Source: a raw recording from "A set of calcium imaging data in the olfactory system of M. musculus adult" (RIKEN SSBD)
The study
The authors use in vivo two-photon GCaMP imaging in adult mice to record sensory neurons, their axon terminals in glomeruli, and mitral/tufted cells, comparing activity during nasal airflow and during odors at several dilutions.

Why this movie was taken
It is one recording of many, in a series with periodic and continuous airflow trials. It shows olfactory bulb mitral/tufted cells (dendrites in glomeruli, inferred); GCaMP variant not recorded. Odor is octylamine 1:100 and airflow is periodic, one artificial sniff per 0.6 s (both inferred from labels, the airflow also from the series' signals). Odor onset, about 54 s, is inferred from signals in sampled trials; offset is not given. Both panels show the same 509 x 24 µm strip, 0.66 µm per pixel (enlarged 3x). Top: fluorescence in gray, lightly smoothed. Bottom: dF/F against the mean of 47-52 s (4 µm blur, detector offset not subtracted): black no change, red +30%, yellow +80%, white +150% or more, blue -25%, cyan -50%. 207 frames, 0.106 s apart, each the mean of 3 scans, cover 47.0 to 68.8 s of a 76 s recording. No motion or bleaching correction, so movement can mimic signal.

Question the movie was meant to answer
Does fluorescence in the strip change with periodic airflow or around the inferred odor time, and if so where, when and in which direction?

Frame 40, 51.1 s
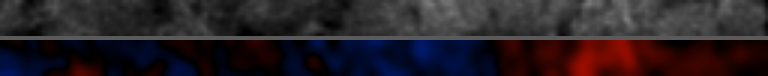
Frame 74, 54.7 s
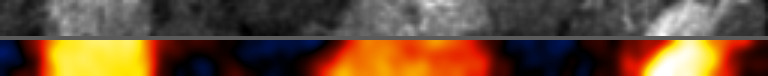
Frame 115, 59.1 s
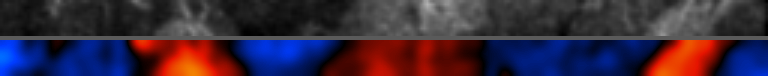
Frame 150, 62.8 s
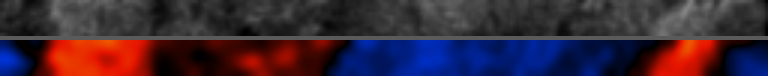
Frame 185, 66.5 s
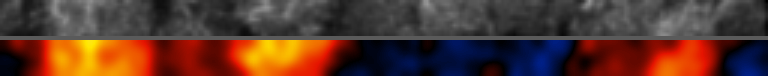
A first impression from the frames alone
Two adjacent glomeruli hand activity back and forth, like a reciprocal switch. Seen: the first responder is near +90% at 54.7 s while its neighbour is near baseline. By 55.0 s the first responder has collapsed and the neighbour is rising. The neighbour then pulses while the first responder stays below baseline. Near 61 s the neighbour fails, and at about 61.8 s the first responder returns and holds while the neighbour's core stays low. The two are almost never strongly active together. From the notes: in steady airflow the first responder follows odor pulses and the neighbour pulses much less. Inference: mutual inhibition through periglomerular or short-axon cells could make the pair winner-take-all, with airflow mode choosing the winner. Two receptors with different affinities and no interaction could also give this. A switch that depends on airflow would be unusual if it lies in the bulb rather than in the input.

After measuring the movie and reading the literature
Neighbouring smell units alternate; a switch is untested
In 2 of 2 recordings with puffed airflow, one mouse smell-processing unit answers the first odor sniff and again after the odor while its neighbour pulses in between, but in 2 of 2 with steady airflow both pulse during most odor cycles, which argues against a strict either-or switch.

The tests that would settle mechanism, sensory axon imaging and silencing one glomerulus, cannot be run on these movies. What follows concerns one glomerular pair in four trials.

In this strip of mitral/tufted dendrites (inferred), one glomerulus (G1) answers the first odor sniff and its neighbour (G2) then pulses until the odor ends. This is seen in 2 of 2 periodic-airflow trials. G2 pulses above its pre-odor maximum in 16 of 16 sniffs, while G1 sits below baseline, though in trial 11 its small pulses still exceed their pre-odor maximum in 5 of 8. G1 returns from about 61.5 s as a slow off-response.

A strict switch does not fit the 2 continuous-airflow trials. G1 pulses in 16 of 16 odor cycles and both pulse in 13 of 16. G2's signal there is a local peak, 60-100 ms later than G1, so it is not merely G1's light. It is weak, however: both exceed +30% in only 1 and 3 of 60 frames, and frame overlap is barely above a shifted-trace null. The first reader's statement that the two are almost never strongly active together therefore holds; the inference of a reciprocal switch does not follow.

G1's off-response appears in 4 of 4 trials, including the two in which it was not suppressed during odor, and begins 0.5-0.75 s after G2 ends. Its first transient decays as its other pulses do. G3 and the far-left region are also suppressed in 4 of 4 trials.

Evidence in the other direction must be stated. Across airflow modes the pair changes inversely: pulse size for G1 about 0.16 to 0.79, for G2 about 0.52 to 0.20. G4 hardly changes, but G6 also falls, so this is not unique to the pair. In continuous trials G2 grows as G1 weakens. Residual sniff coupling is unresolved because the test had power of only 0.65. Partial, one-way inhibition remains possible; different flow sensitivity of the two inputs is simpler.

The nearest opened paper, PMC8059884, shows facilitating, adapting and suppressive glomerular inputs, with MT suppression usually present in the input. Left as possibly new is the inverse change with airflow mode, but the source paper was not found and its Fig. 8 or S8 may plot it.

Processing: three-scan averaging to 0.106 s limits lag precision; blur mixes borders; display gamma and black level distort gray amplitudes but not order, and colour values agree. The 22 s excerpt omits the rest of the 76 s. Registration is below 0.4 pixel except in 19 frames of the two periodic trials where it failed; none of these explains the onset sequence as far as the listed frames show.

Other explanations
1. Winner-take-all mutual inhibition. For: order in 2 of 2 periodic trials; never both strongly active in most frames; inverse change with airflow. Against: both pulse in 13 of 16 continuous sniffs; G2 stays at or just above baseline during G1's off-response (colour +0.04 to +0.07); delayed return of G1; G1 falls first. About 5%.

2. One-way or partial inhibition of G2 by G1. For: G2 smaller when G1 is strong; G2 grows as G1 weakens in continuous trials. Against: no reliable residual trade-off (low power); G6 also smaller in continuous flow; G2 grows in periodic trials without G1 weakening from activity. About 20%.

3. Airflow or odor-delivery timing differs between modes and alone sets both amplitudes. Stimulus traces are absent, so untestable. Compatible with the preferred account.

4. Source of G1's suppression: sensory input (adaptation, saturation, odor inhibition) or broad inhibition in the bulb. PMC8059884 favours input in most suppressed glomeruli; suppression at several sites fits either. Cannot tell here.

5. Artefact. Registration shifts stay below 0.4 pixel, apart from 3 frames (main) and 16 (trial 11) where the estimator jumped about 70 pixels; those listed are frame 147 or later, in the off-response, with no vertical shift, so probably matching failures. A known test shift was recovered. Light spread: the gap follows G1 at zero lag (r 0.93-0.95), so some of G2's continuous signal may be G1 light, but the local G2 peak excludes this as the whole cause. About 5% for the main sequence.

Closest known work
Nearest: PMC8059884 (opened in passages). Glutamate input to mouse MT cells over successive inhalations shows facilitating, adapting and suppressive types, differing between glomeruli for one odorant; MT suppression nearly always comes with glutamate suppression. Same: these response types. Left as new: a neighbouring pair whose followers of the same odor change inversely between periodic and continuous airflow; not seen in the passages read.

PMC11908152 (opened in passages): mitral/tufted glomeruli are excited, suppressed or non-monotonic with concentration; high-affinity ones are prone to suppression and modelled with intra- and interglomerular inhibition. Differs: awake mice, other odors, no airflow mode.

PMC3027679 (opened in passages): nasal flow rate reshapes rat MT odor responses; continuous clean airflow gives no respiration-linked slow rhythm. Differs: rat electrophysiology, no glomerular pairs.

PMC6397952 (opened in passages): some MT cells respond to concentration increases or decreases across sniffs. Relevant to on/off types only.

PMC3578271 (abstract only): juxtaglomerular neurons code odor onset and offset.

PMC6565375 (abstract only): periglomerular and short axon cells inhibit each other; a possible substrate, not a switch between glomeruli.

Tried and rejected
- Frame co-activity: weaker than first computed. Gray panel at +0.3: 22 and 27 frames against 16.8 and 20.5 expected. Colour panel with circular-shift null: marginal at +0.1, absent at most other thresholds. Replaced by sniff counts.
- Frame overlap in periodic trials: at chance, so it shows no exclusion either.
- Residual coupling: underpowered, unresolved.
- Raw cycle-mean anticorrelation (-0.56 to -0.87): slow opposite trends; G1 correlates up to 0.95 with distant regions. Not proof of coupling, but not against it.
- Pre-odor antiphase of G1 and G2 in periodic trials (high-pass r -0.55, -0.57; 147 and 176 degrees): present before odor. Different airflow phase or coupling; unresolved. No rhythm in continuous flow.
- Off-response as release from G2: delay and presence in 4 of 4 trials argue against it.
- Bleed as the whole of G2's continuous pulses: excluded by the local peak.
- Motion: see rivals; 19 frames not registrable by this method.

